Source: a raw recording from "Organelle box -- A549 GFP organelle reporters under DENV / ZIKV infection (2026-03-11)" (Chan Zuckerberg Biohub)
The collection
Live A549 human lung adenocarcinoma cells, each well carrying one GFP-tagged organelle marker, were imaged in 3D every 6 hours on a spinning-disk confocal in two uninfected wells, a dengue well and a Zika well. For this marker there are 9 dengue fields, 9 Zika fields and 17 uninfected fields. Fields of one well may overlap and are not independent replicates.
This movie: one field of well C6, to which dengue virus was added; dose not given. Left panel: GFP-tagged GOLGA2, a Golgi apparatus marker, as a maximum projection that may not span the cells' whole depth. Right panel: label-free phase of the same field, one plane, reconstructed from brightfield. No channel reports which cells are infected. Four frames, at 0, 6, 12 and 18 h after the first; filming began an unspecified few hours after virus addition. 0.353 µm per pixel. GFP is reduced in size, shown with gamma 0.7 and fixed contrast, and can saturate; bleaching, drift and focus are uncorrected. Cells can move, divide or detach unseen between frames. The field was not chosen for what it shows and may be uneventful.

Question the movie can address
Do the distribution and brightness of the Golgi marker, and the cells' appearance in phase, change over 18 h, and how do they compare with the uninfected and Zika fields?

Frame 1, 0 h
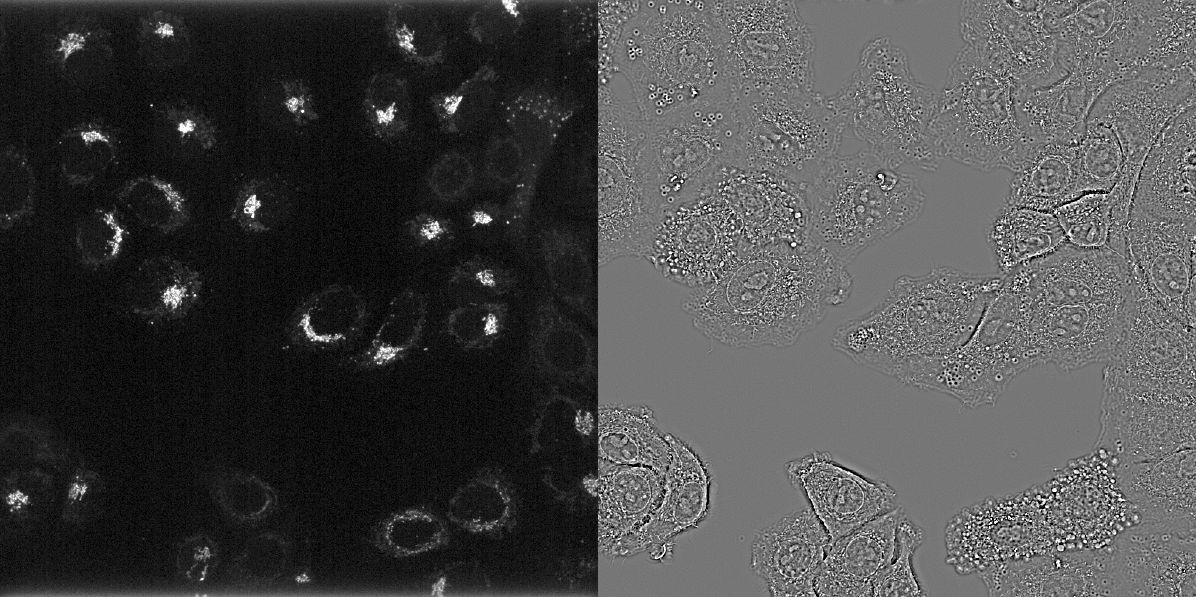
These A549 lung epithelial cells carry GFP on GOLGA2 (GM130), a matrix protein on the cis face of the Golgi, where cargo from the ER arrives. In interphase mammalian cells, dynein usually gathers Golgi stacks along microtubules near the centrosome, and the stacks link into a ribbon beside the nucleus. Dengue depends on this pathway: from other work, it replicates on remodelled ER, buds into the ER lumen, and passes through the Golgi, where its glycoproteins are processed and furin cleaves prM. The experiment asks whether Golgi organization changes as infection could progress.

Most cells now hold an intact, centralized Golgi, seen as one dense juxtanuclear cluster or a crescent hugging the nucleus. A few differ: some lower cells have marker nearly encircling the nucleus, and one large cell toward the right edge carries dim, scattered puncta. Golgi shape varies between uninfected cells too, so these forms cannot be assigned to virus, particularly only hours after its addition.

In phase, the cells form flat, well-spread islands with clear nuclei and nucleoli. Several are packed with round, refractile bodies, probably lipid droplets or vacuoles, which could reflect metabolism or stress. The frame therefore gives an early, mixed baseline, not a pre-virus state.

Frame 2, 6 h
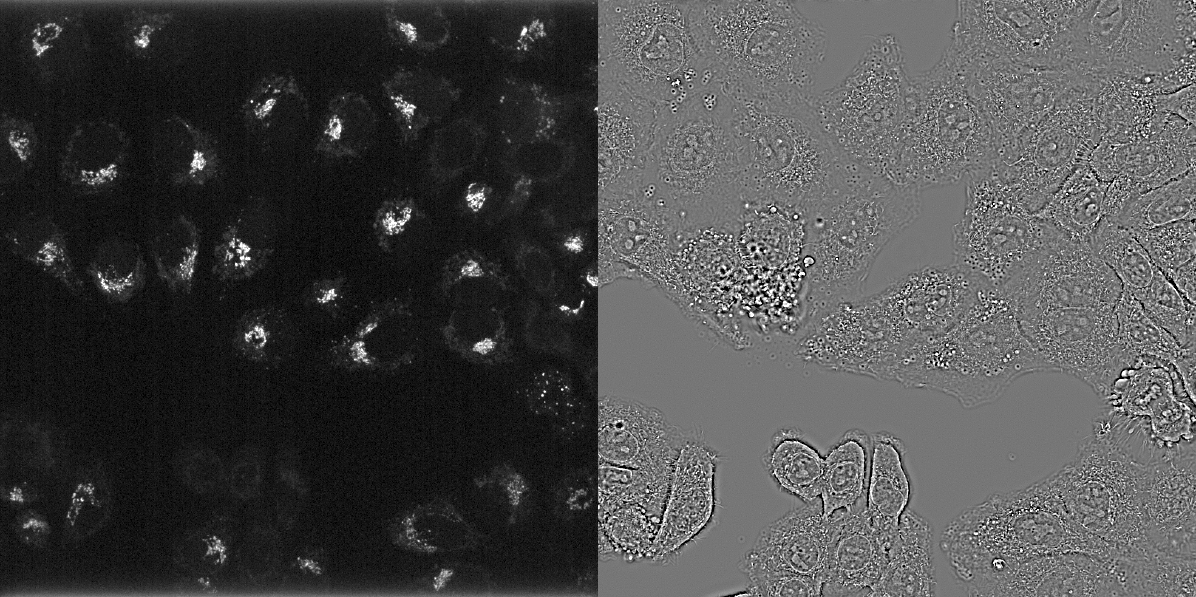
Most cells keep their Golgi gathered beside the nucleus, so six hours bring no field-wide dispersal. Several clusters look looser, with separate bright elements or a ring around a dark centre, but their typical spread barely changes (median radius about 2.8 to 3.0 µm). The two lower cells with nearly encircling marker were the droplet-packed pair; both have now flattened, lost most of their refractile bodies and drawn the Golgi to one side. Golgi shape and cell condition therefore changed together, and away from dispersal.

One cell near the right edge has GOLGA2 in scattered puncta, while phase shows two blebbing lobes, each with a coarse granular mass, anchored by retraction fibres. This fits late division: mitotic kinases such as CDK1 phosphorylate GM130 and the GRASP proteins, and the ribbon comes apart. Without a DNA label, injury is not excluded. Division cannot easily explain a second exception: the large flat cell at upper right still seems to carry dispersed puncta, as it did at 0 h, so its scattering looks persistent.

In the upper-left island, coarse vacuole-like bodies lie beside and over cells in the place where two cells were already packed with refractile bodies. The cells there still have crescent-shaped juxtanuclear Golgi, so this local stress, if it is stress, has not dispersed the organelle.

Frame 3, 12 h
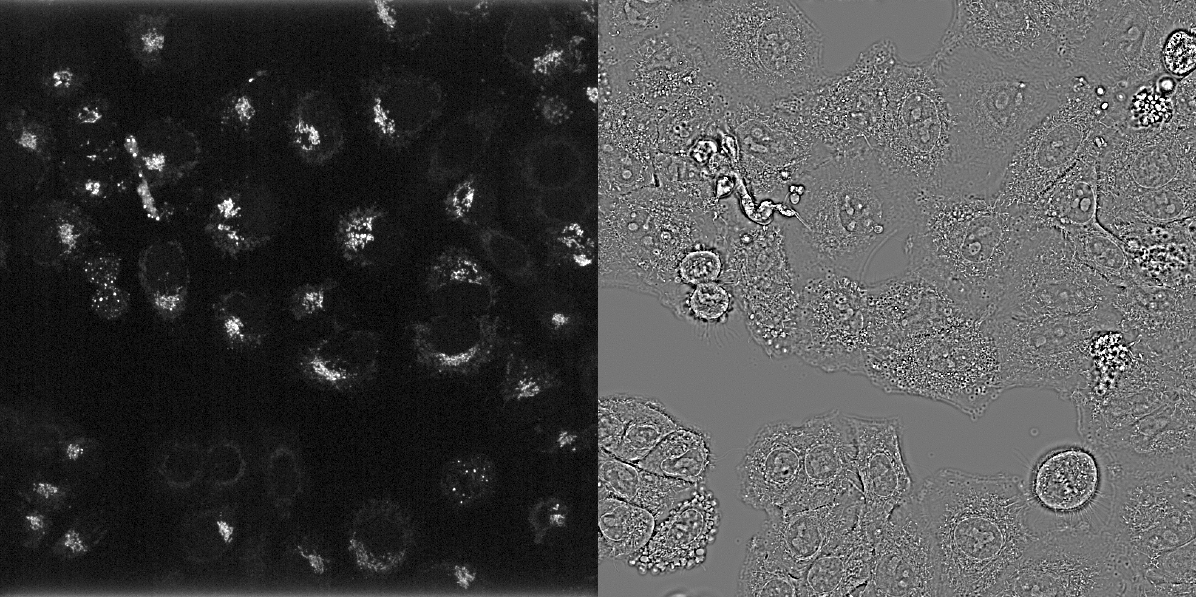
Two processes now separate: ordinary division, which takes the Golgi apart temporarily, and cell death. At the free edge of the left island, two small round cells press together, each with GOLGA2 in scattered puncta, as expected of daughters late in division before their fragments regather. A large, smooth, round cell in the lower right, about 23 µm across, also has dispersed puncta and is probably in mitosis. It may be one of the formerly droplet-packed pair, since the other has shifted by a similar distance. Where the lobed cell lay at 6 h, flat cells now carry juxtanuclear Golgi, which favours division for it; the granular body beside them holds almost no marker.

Death appears elsewhere. Above the round pair, shrunken, twisted remains hold smeared marker. Their source is unknown: the coarsely vacuolated patch lay about 35 µm away, and its place is now taken by the round pair and a flat cell with intact Golgi, so the cells there probably survived. At upper right, where the flat cell had scattered Golgi at 0 and 6 h, a shrunken granular body now holds hazy puncta. That cell has probably died, though its collapse is unseen.

Most attached cells keep a juxtanuclear Golgi, some in looser or split clusters, so no field-wide dispersal appears. Neither the divisions nor these deaths can be assigned to dengue without an infection marker.

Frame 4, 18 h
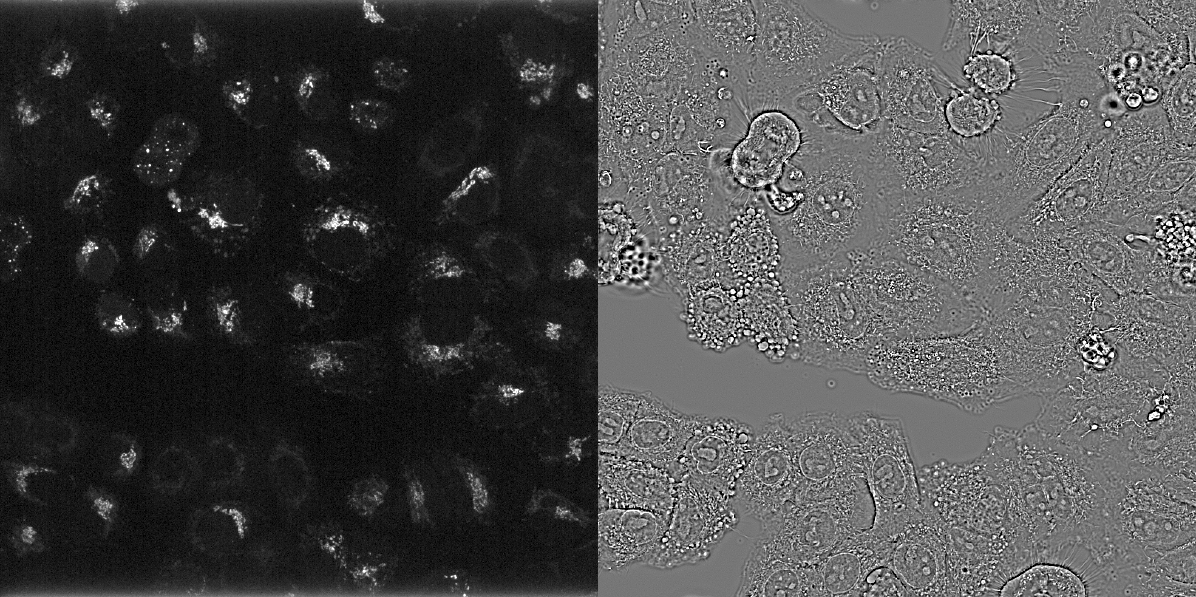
Division continues, and the GOLGA2 patterns now support a reversible Golgi cycle. In the upper-left island, a peanut-shaped cell is apparently in cytokinesis, its marker in sparse puncta over a diffuse haze. Toward the upper right, two rounded neighbours anchored by retraction fibres look like newer daughters; at least one has coarser clusters, as if its Golgi fragments are regathering. A large rounded cell at the lower edge, only partly in view, may be entering division. Where the large round cell sat at 12 h, two flat neighbours now carry elongated, nearly parallel Golgi. They are probably its respread daughters, which strengthens the mitosis reading.

The earlier pair at the free edge is also gone. Attached cells there have juxtanuclear Golgi again, yet they are rimmed and packed with refractile droplets or vacuoles, so accumulating these bodies does not itself disperse the Golgi.

Damage persists: the twisted remains have shrunk to a small marked fragment, and granular bodies sit at upper right and near the right edge. At the left edge, scattered GOLGA2 lies in a contracted cell, while the blebbed body pressed against it carries little marker; division or injury could explain that cell.

Most interphase cells still have juxtanuclear Golgi after 18 h, without field-wide dispersal. This does not exclude infection, because nothing here reports which cells are infected.

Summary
The Golgi receives cargo from the ER and, from other work, matures dengue particles. GOLGA2 (GM130) marks its cis side, which dynein usually gathers near the centrosome. At 0 h most A549 cells have this marker beside the nucleus as a compact cluster or crescent, and a few have near-rings or puncta. At 6 h several clusters look looser, but most remain juxtanuclear. A two-lobed cell with scattered GOLGA2 is probably dividing, since flat cells with gathered Golgi lie there at 12 h.

At 12 h a large round cell and a small round pair carry dispersed puncta, as expected in mitosis. By 18 h two flat neighbours with elongated Golgi occupy the round cell's place, probably its daughters after reassembly, and another cell is apparently in cytokinesis. Death runs alongside: twisted, marked remains of unknown source appear at 12 h and shrink by 18 h, and a granular body replaces a flat cell whose Golgi was scattered at 0 and 6 h. Surviving islands spread and partly close the spaces between them.

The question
The Golgi marker stays juxtanuclear in most interphase cells, with a steady median radius (2.8 to 3.0 µm in all frames) and no field-wide dispersal. Division explains most scattered puncta, but not the flat cell that probably died. Bright Golgi regions dim by about 23% over 18 h, while total signal ends within about 4% of its start and more Golgi come into view. A second dengue field dims by 23% and one Zika field by 20%, against 7 to 12% in three uninfected fields. The gap shrinks with a stricter brightness cut-off, and bleaching, saturation and focus are uncorrected, so it is only suggestive.

Dividing cells, droplet-filled cells and near-ring Golgi also occur in uninfected fields. Granular or collapsed bodies differ more: by 18 h several lie in this field, the other dengue field and the Zika field, but hardly any in the uninfected fields. This fits virus-related death, yet each virus has one well and no infection marker, so well differences remain possible. In other cell types, dengue and Zika dispersed GM130 by 48 h after infection at a high dose [PMC8648732]; this movie may be too early, or too few cells may be infected, to show that.

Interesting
1. Neighbouring cells in the lower island show only dim, ring-like GFP at 6, 12 and 18 h beside brightly marked cells. Similar dim groups occur in uninfected fields, so virus need not cause them; they may be low-expressing clones, with residual signal or autofluorescence around the nucleus. The dimness is clear; its cause is uncertain. Endogenous GM130 staining, beside GFP and an untagged control, would separate reporter loss from Golgi loss.

2. The probable daughters at 18 h hold elongated, nearly parallel Golgi. Sister cells may inherit mirrored centrosome positions that guide where fragments regather. Confidence is low, from one pair whose division was unseen. Imaging every few minutes with centrosome and DNA markers would test it.

3. Refractile bodies seem to come and go in surviving cells. The lower-right pair loses them by 6 h, and one of the pair probably divides. Upper-left cells beside coarse vacuoles at 6 h keep their Golgi, and their place holds a dividing pair and a flat cell at 12 h; droplet-packed cells lie there at 18 h. These bodies may therefore reflect reversible lipid or vacuole turnover more than approaching death. Confidence is moderate that they change, low on mechanism and cell identity. Lipid, lysosome and death dyes, with dengue NS3 or dsRNA staining, could distinguish these.

